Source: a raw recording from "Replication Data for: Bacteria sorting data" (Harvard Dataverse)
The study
The deposit holds the videos and images taken of group A Streptococcus inside a deterministic lateral displacement (DLD) device (device 1) and in batch. A DLD device is a microfluidic pillar array that sorts particles by effective size. The species is non-motile, so movement is passive. Strain and whether the bacteria were alive are not recorded.

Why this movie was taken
It is one of several short clips of passages along pillar rows; others show outlets and a reservoir. The authors cropped it to about two pillar rows, in what is inferred to be the section with the first critical diameter. Flow runs left to right. Large fixed circles are pillars; small moving objects are inferred to be bacteria or clusters. Top: transmitted light (probably brightfield), no fluorescent marker. Bottom: the same frames, smoothed, with static background and pillar vibration subtracted; mid-grey is no change, dark and bright are optical contrast, faint pillar outlines are artefacts. All 81 frames are shown, enlarged 2x, from a JPEG-compressed source. The file name says 40X; frame interval, duration, flow rate and µm per pixel are unknown. No stimulus is recorded.

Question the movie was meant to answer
What path does a bacterium or cluster take relative to the pillar rows as flow carries it through the array?

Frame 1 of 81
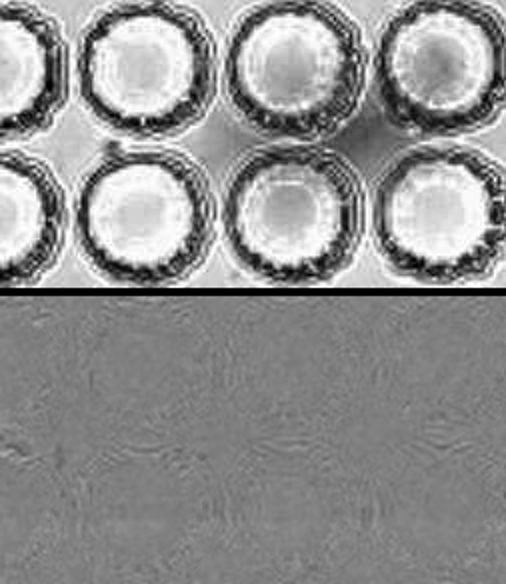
Group A Streptococcus (*S. pyogenes*) is a round, non-motile coccus, roughly a micrometre across in other work, that divides along one axis and often leaves its daughters joined as pairs, chains or clumps. A cell here therefore goes where the liquid takes it, and the number of cells still attached sets its effective size. In a DLD array, each pillar splits the flow into streams. A particle smaller than the critical size stays in its stream and weaves between rows, while a larger one is pushed off the pillar wall into the next stream and is displaced along the row. Chains complicate this, because they can rotate or bend and so present different widths to a pillar. The clip asks which path a bacterium or cluster takes.

At this moment the lane between the two rows holds no clearly identifiable bacterium. The subtracted view shows only a faint dark smudge in the open space between the first and second columns, possibly an arriving cell or cluster but too weak to call from one frame. The dark speck on the upstream shoulder of the lower second pillar disappears on subtraction, so it is stationary, probably adhered material; whether it is bacterial is unknown.

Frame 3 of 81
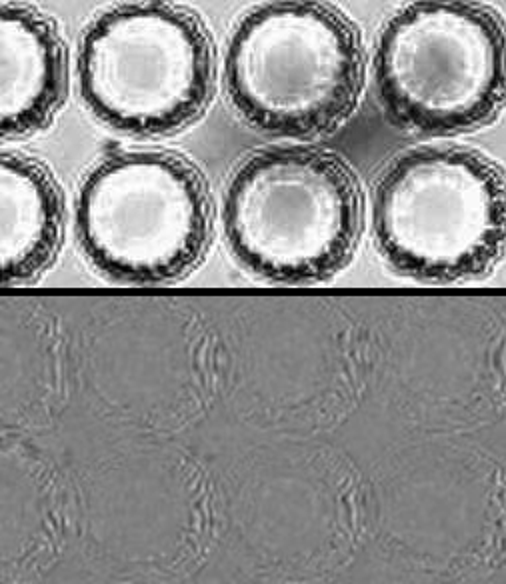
The faint candidate in the opening between the first and second columns now looks a little more like suspended material carried by the flow. Its weak smudge persists through all three frames and creeps downstream, toward the lower second pillar, by only a small fraction of a pillar diameter. If it is a coccus or a small cluster, it is probably in slow liquid, because flow slows where the gap widens and close to a pillar or channel wall. Its contrast is still too low to tell one cell from several, and it has not yet met a pillar that would reveal its path.

Fainter dark spots also appear in the next opening and in the gap between the first pillars, but neither can be identified as bacteria, and the crescents on the pillar edges are residual vibration. The speck on the lower second pillar stays put while liquid passes, in keeping with adhesion.

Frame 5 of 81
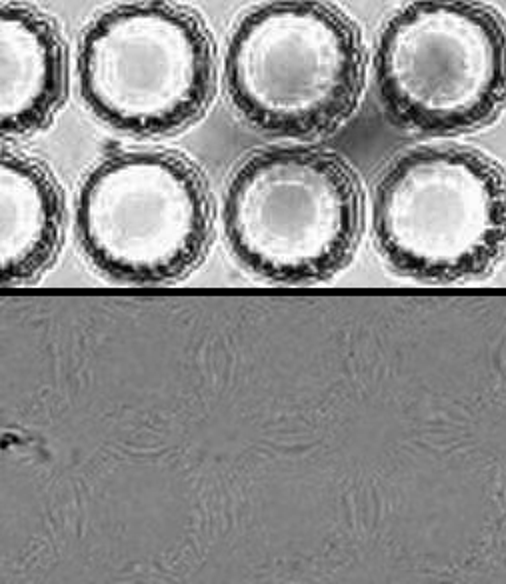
A much stronger candidate for a streptococcal chain or cluster is now being carried through the gap between the first pillars. Over these frames a dark body enters from upstream and advances a few percent of a pillar diameter per frame. The fainter material ahead of it, near the downstream shoulder of the lower pillar, moves with it, so the weak spot noted earlier in this gap was probably its leading part. Cocci still joined after division could form such an extended, uneven body, with some cells out of focus, but separate clumps travelling close together or non-bacterial debris would look similar. Its full length is still hidden upstream.

The faint smudge in the first opening keeps creeping downstream only slightly more slowly, so its small steps may reflect closely spaced frames rather than unusually slow liquid. The newcomer has not reached the second column, so whether it weaves or is displaced remains unknown.

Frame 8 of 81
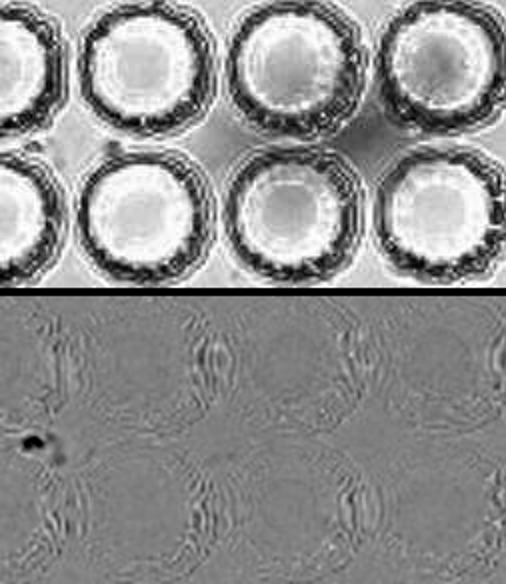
The suspected streptococcal cluster is leaving the gap between the first pillars and entering the wider opening, still carried passively by the flow. Its trailing end is now in view with no further dark material behind it, so the main body is a compact clump, or a short bent chain, about a sixth of a pillar diameter long. Its arched outline in frames 6 and 7 would suit cocci folded together, but individual cells are not resolved and changing focus could alter the outline.

The weaker material ahead also moves downstream, yet more slowly, so the space between them shrinks slightly. Liquid slows as the gap widens, so the leading part would decelerate first; a flexible chain folding up, or two separate clumps, would look alike. That leading part also drifts slightly toward the lower row, around the first pillar's shoulder, whereas the main body barely shifts sideways. Neither has reached the second column, so the path is still undecided.

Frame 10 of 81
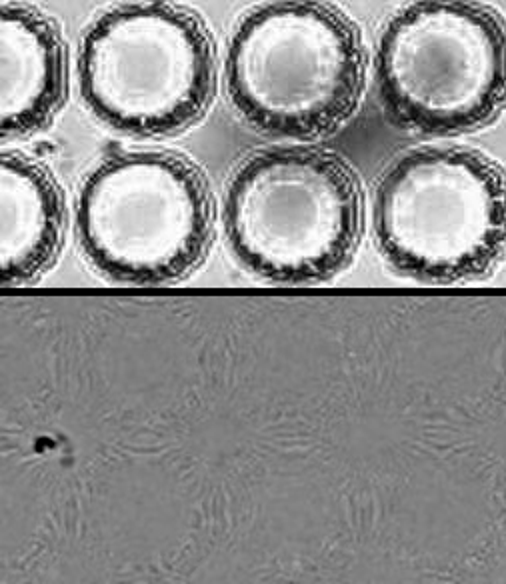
The suspected streptococcal aggregate now looks more like one bent chain than two separate clumps. A weak curved band runs from the front of the dark body to the fainter lump nearer the lower row, and all three parts travel together. Cocci still joined after division could form this hooked line, with the weaker stretch lying out of focus or containing fewer cells. Clumps that only overlap in projection remain possible.

The rear still moves nearly twice as far per frame as the front, roughly 4 to 5% versus 2 to 3% of a pillar diameter, so the aggregate keeps shortening along the flow. The dark part also changes from a low arch to a clearer hook. Liquid that slows as it spreads into the opening would compress a flexible chain lengthwise and could make it buckle; rotation of a stiff curved chain would look similar. The main body drifts very little sideways and has not met the second column, so its sorting path is still undecided.

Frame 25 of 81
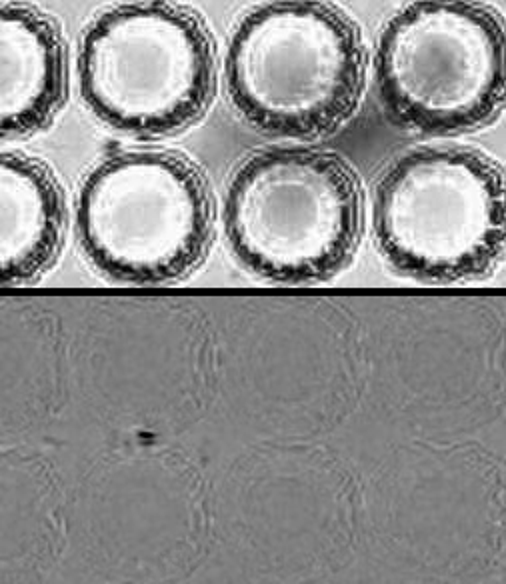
The suspected streptococcal aggregate is now being drawn through the narrow gap between the two second pillars, still in the same lane between the rows. It moves about 4% of a pillar diameter per frame in the opening and roughly 6 to 10% near the gap, as expected where liquid speeds up through a constriction. On the way in it shifts about 8% of a diameter toward the upper row, from the lower to the upper half of the lane, and passes the fixed speck without sticking.

The aggregate's front and rear also change places. The faint lump that led it, close to the lower pillars, is nearly a fifth of a diameter ahead at frame 10 but level with the dark hook by frame 21. Liquid is slower beside a pillar wall, so a chain with one end there would probably be turned over; a separate clump in slower liquid would be overtaken in the same way. The hook gives way to a thin streak from about frame 23, but dark pillar edges hide part of any body in the gap, so this shows neither stretching nor cell loss.

The first faint body went through this gap ahead of it, at about frames 14 to 17, and swung back toward the lower row. One passage cannot separate displacement from weaving, because a small particle also stays in its lane past most pillars.

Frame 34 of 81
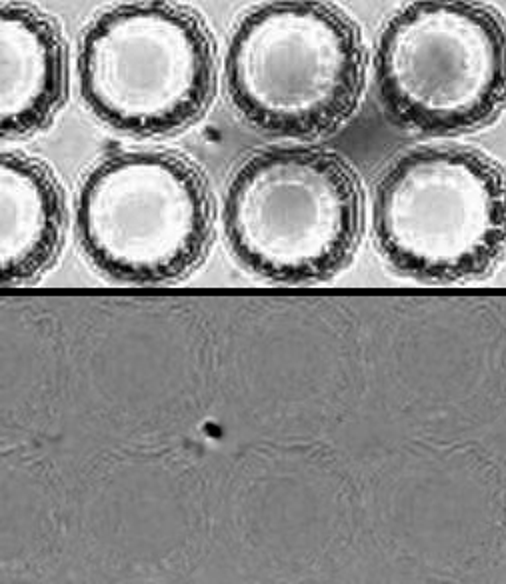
The suspected streptococcal aggregate has passed the second pillars and is slowing in the next opening, as expected where the lane widens. Its steps fall from about 6 to 8% of a pillar diameter per frame to between 4 and 5%. It is now a solid, tilted oval roughly a seventh of a diameter long. The solid form was already back by frames 26 to 28, before the aggregate slowed, so clearing the dark pillar edges probably explains more of it than a chain folding in decelerating liquid. Its return also supports the caution that fading in the gap did not mean cell loss.

Weaker material travels with it nearer the lower row, but now lies entirely behind, whereas before the gap most of it lay ahead. A chain that turned over would look like this, and so would a dark clump that overtook a slower one.

The aggregate drifts about 5% of a diameter toward the upper row after the gap, so it rides the upper side of this opening after riding the lower side of the last. The faint body just ahead has instead kept to the lower side. Liquid dividing around the upper and lower pillars would carry bodies apart like this; a push off the lower pillar could add to the aggregate's shift, so displacement is not yet shown.

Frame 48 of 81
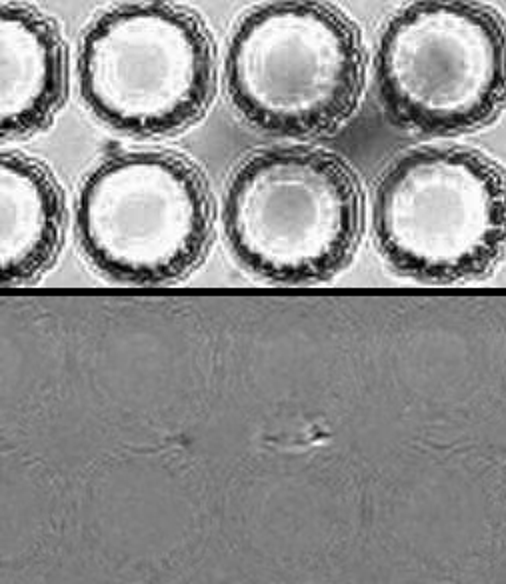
The suspected streptococcal aggregate is emerging from the third gap in the same lane, having crossed its narrowest part at about frames 44 to 45, and the narrowing has drawn its parts out along the flow. Its dark front speeds up from about 4% to between 7 and 9% of a pillar diameter per frame. The trailing material lags, widening the spacing from roughly a seventh to over a third of a diameter, and lines up behind it. A flexible chain would stretch this way as its front enters faster liquid first, and a faint beaded line joining the parts around frames 43 to 45 hints at a link. Two separate clumps would also spread apart. The dark front looks much smaller and fainter here, but the third pillars' dark edges cut its contrast, so this is no evidence of cell loss.

The earlier drift toward the upper row reverses almost completely as the lane narrows, which favours streamlines spreading and converging over a lasting push off the lower pillar.

A second, weaker body, possibly bacterial, enters the first opening at about frame 32 and follows through the second gap without visibly sticking at the speck. Several bodies sharing a lane still fit either weaving or displacement.

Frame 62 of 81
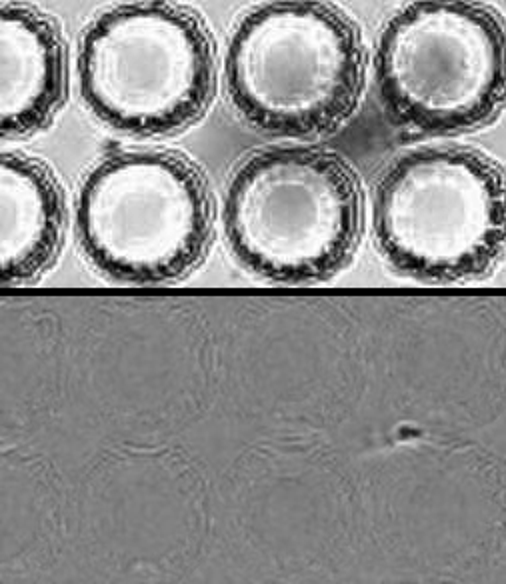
The suspected streptococcal aggregate slows again in the third opening and speeds up as it enters the gap between the fourth pillars, as liquid in a lane that widens and narrows would carry it. Its steps fall to about 4% of a pillar diameter per frame, then rise to between 6 and 8%. Its shape does not follow the same cycle: from about frame 51 it keeps two lobes, a larger dark one with a smaller one just ahead, and its length barely changes until it nears the gap. The smaller lobe could be a few cocci at the leading end of a short chain, but individual cocci remain unresolved. A dark patch in the background here reduces contrast, so its smaller appearance need not mean lost cells.

The trailing material closes from over a third of a diameter behind to about a quarter or less, then keeps pace, which suits a flexible tail but also a separate clump decelerating later.

The aggregate again drifts about 4% toward the upper row and partly returns by frame 62. This second reversal strengthens the case for following spreading and converging streamlines, though displacement within the same lane is not excluded.

The second body resolves into two weak spots, perhaps a loose pair of clumps, before fading against the third pillars' edges.

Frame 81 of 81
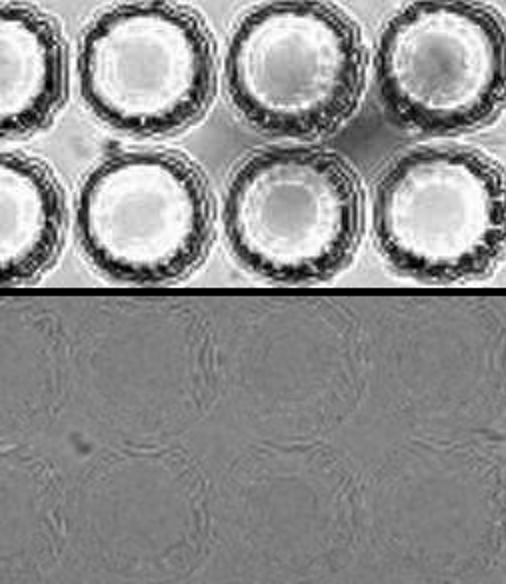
The suspected streptococcal aggregate crosses the fourth gap at about frames 65 to 66 and leaves the view just beyond it without changing lanes. It moves 6 to 7% of a pillar diameter per frame. Once past the narrowest point it drifts about 4% toward the upper row, as it did after the second and third gaps, as expected if spreading liquid carries it around the upper pillar. Its dark body is solid again by frames 68 to 70, about a fifth of a diameter long, and has gone by about frame 76.

The weaker material follows in two parts, roughly a sixth and two fifths of a diameter behind at frame 71. Most of it leaves by about frame 80, with fainter wisps still behind. This repeated close spacing makes a flexible chain tail more plausible, but clumps sharing the same liquid could also travel together.

Meanwhile another faint, bent body, possibly a small chain or cluster, enters the first opening at about frame 64 and slows to 2 to 3% of a diameter per frame. It is slower there than the aggregate was, probably because it rides closer to the lower pillars. It approaches the fixed speck without reaching it.

The clip therefore shows passive travel along one lane, with small sideways swings at each opening. A weaving particle may need more columns before switching lanes, so neither weaving nor displacement is established by the track alone.

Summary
Group A Streptococcus is a non-motile coccus whose daughters can stay joined, so liquid carries it and the number of attached cells sets its effective size. In this clip a suspected chain or cluster enters between the first pillars at about frame 4. It takes a steady 20 frames per pillar spacing, crossing the second gap near frame 25, the third near 45 and the fourth near 65, and leaves by about frame 76. It moves about 4% of a pillar diameter per frame in the wide openings and 6 to 10% in the gaps. It rides the lower side of the lane in the first opening, crosses to the upper side on entering the second gap, and then swings toward the upper row and back around each later gap. Weaker material that first leads it is overtaken near the second gap (frames 10–26) and trails it to the exit. Other faint bodies use the same lane, one ahead of it and others behind, and one is still approaching the second column at frame 81. A speck on the lower second pillar never moves. Single cocci are never resolved, so bacterial identity is inferred.

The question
Partly answered. The suspected aggregate passes three successive gaps (frames 25, 45 and 65) and leaves between the same two rows, without crossing to another lane or visibly sticking. It drifts 4 to 5% of a pillar diameter toward the upper row after each gap, and the drifts after the second and third gaps reverse almost completely, which fits following local streamlines. The authors labelled this clip "displaced". The track agrees with that but does not prove it: a displaced particle keeps its lane, but a weaving one also does so for several pillars before switching, and about three spacings with unknown row tilt and scale are too few. The aggregate's blurred width is roughly half the visible gap or more; in an array built to sort pneumococcal chains the critical size was about a third of the gap (PMC7770818), so displacement is plausible. In three companion clips with the same label, bodies also keep one lane and swing at each pillar, but always toward the lower row. A longer track of the same body would decide it.

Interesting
First, near the second gap the aggregate changes sides of the lane while its weaker front falls behind. Slow liquid beside the lower pillar could have turned a chain over, or a separate clump was overtaken. I am confident in the overtaking, less in a link. A turning chain would present different widths to each pillar, which would affect sorting. Faster, sharper imaging with a cell-wall label, comparing chains with single cocci, would test it.

Second, the trailing material stretches to over a third of a pillar diameter behind near frame 48, then closes up, joined by a faint beaded line around frames 43–45. It could be a chain tail, cells linked by sticky surface material, or a separate clump. Confidence in a link is low to moderate. The dark body's own thinning in the gaps is weak evidence for stretching, because a compact body in a companion clip also fades to a streak there. Membrane labelling, or comparison with single cells, would help.

Third, the speck on the upstream side of the lower second pillar stays throughout while bodies pass. It could be adhered streptococci beginning to foul the array, or debris; I am unsure. DNA and viability stains, longer recording and a cell-free control would distinguish these.

